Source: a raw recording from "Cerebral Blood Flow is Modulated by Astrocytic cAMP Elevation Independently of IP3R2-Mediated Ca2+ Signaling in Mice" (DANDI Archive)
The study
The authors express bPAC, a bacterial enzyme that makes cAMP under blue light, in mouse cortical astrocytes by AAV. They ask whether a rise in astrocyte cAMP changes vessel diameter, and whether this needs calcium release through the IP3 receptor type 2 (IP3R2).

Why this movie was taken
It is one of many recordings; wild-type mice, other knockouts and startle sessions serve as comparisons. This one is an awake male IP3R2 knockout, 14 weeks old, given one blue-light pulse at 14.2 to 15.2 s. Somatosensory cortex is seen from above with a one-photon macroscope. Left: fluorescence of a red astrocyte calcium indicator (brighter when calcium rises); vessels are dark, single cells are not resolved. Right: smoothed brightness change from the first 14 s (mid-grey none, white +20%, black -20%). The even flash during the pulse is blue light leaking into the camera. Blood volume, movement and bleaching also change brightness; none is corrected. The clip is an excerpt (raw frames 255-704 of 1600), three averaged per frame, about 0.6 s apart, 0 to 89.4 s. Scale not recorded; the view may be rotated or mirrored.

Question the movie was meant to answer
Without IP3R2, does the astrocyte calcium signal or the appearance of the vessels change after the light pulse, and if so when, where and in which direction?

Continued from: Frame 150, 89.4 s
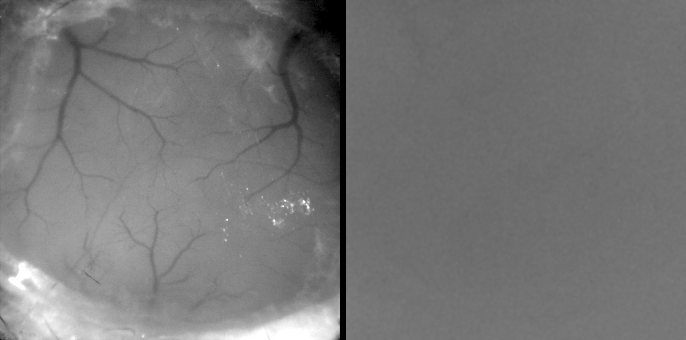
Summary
Astrocyte processes fill the cortex and wrap its vessels. Their calcium indicator glows while blood absorbs its light, so brightness mixes calcium with blood volume. Mural cells set vessel calibre. In this mouse bPAC can raise astrocyte cAMP, but the IP3R2 calcium-release route is missing.

Before the pulse (0 to 13.8 s), tissue swung by about a percent and vessel traces came and went within seconds. Light leak hid the cortex at 14.4 to 15.0 s. From 15.6 to 20.4 s the tissue was 1 to 2.5% above baseline on average, and 4 to 5% near the first trunk's lower branches. It then fell, crossing baseline at about 22 s and reaching 3% below by 28.2 s, where it stayed, between roughly 1 and 4% below, until 89.4 s. The first tree's trunk and upper branches looked 3 to 4% wider from about 24 to 44 s and slowly narrowed afterwards. Fast, mostly shared swings of all three trees continued throughout, with the strongest paling at 65.4, 71 and 74 s. No wavefront appeared.

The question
The movie answers this partly. Without IP3R2 the astrocyte signal shows no large or spreading rise after the flash, but a small one: it is greatest near the first trunk's lower branches at 16 to 20 s and weakest beside the second trunk. It exceeds the resting swings. A repeat in this mouse and two other knockouts show similar rises; a wild-type recording of the study reaches about 9.5% averaged over the field, against 2.5% here. Some calcium is probable, though an indicator light artefact is not excluded.

The vessels show a small, lasting change: the first tree widens by about 4%, while the second does not. The repeat in the same mouse gives 2.5 to 3%, but the other animals' vessels are less consistent. This suggests slight dilation without IP3R2; its cause is unproven. The tissue dimming of about 3% could be fuller capillaries or lower calcium. The flash hides the first second, and no recording without bPAC was compared.

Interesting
The first tree widens over seconds and narrows over tens of seconds, while the second trunk does not (24 to 55.8 s). An artery relaxing after astrocyte cAMP rises would do this. I am moderately sure of the widening and unsure of its cause. Two-photon diameter measurement and light without bPAC would test it.

The post-pulse brightening is strongest on the same side of the window in every animal compared. Uneven bPAC or indicator expression, or uneven blue light, could explain that. I am fairly sure of the pattern. Mapping expression and light, with a calcium-insensitive red fluorophore, would separate calcium from artefact.

All three trees pale together at 65.4, 71 and 74 s without widening, and tissue brightens with them. Defocus should blur and widen the vessels, so less blood or briefly flattened vessels fit better. I am moderately confident. Haemoglobin imaging with motion and pupil recording would help.

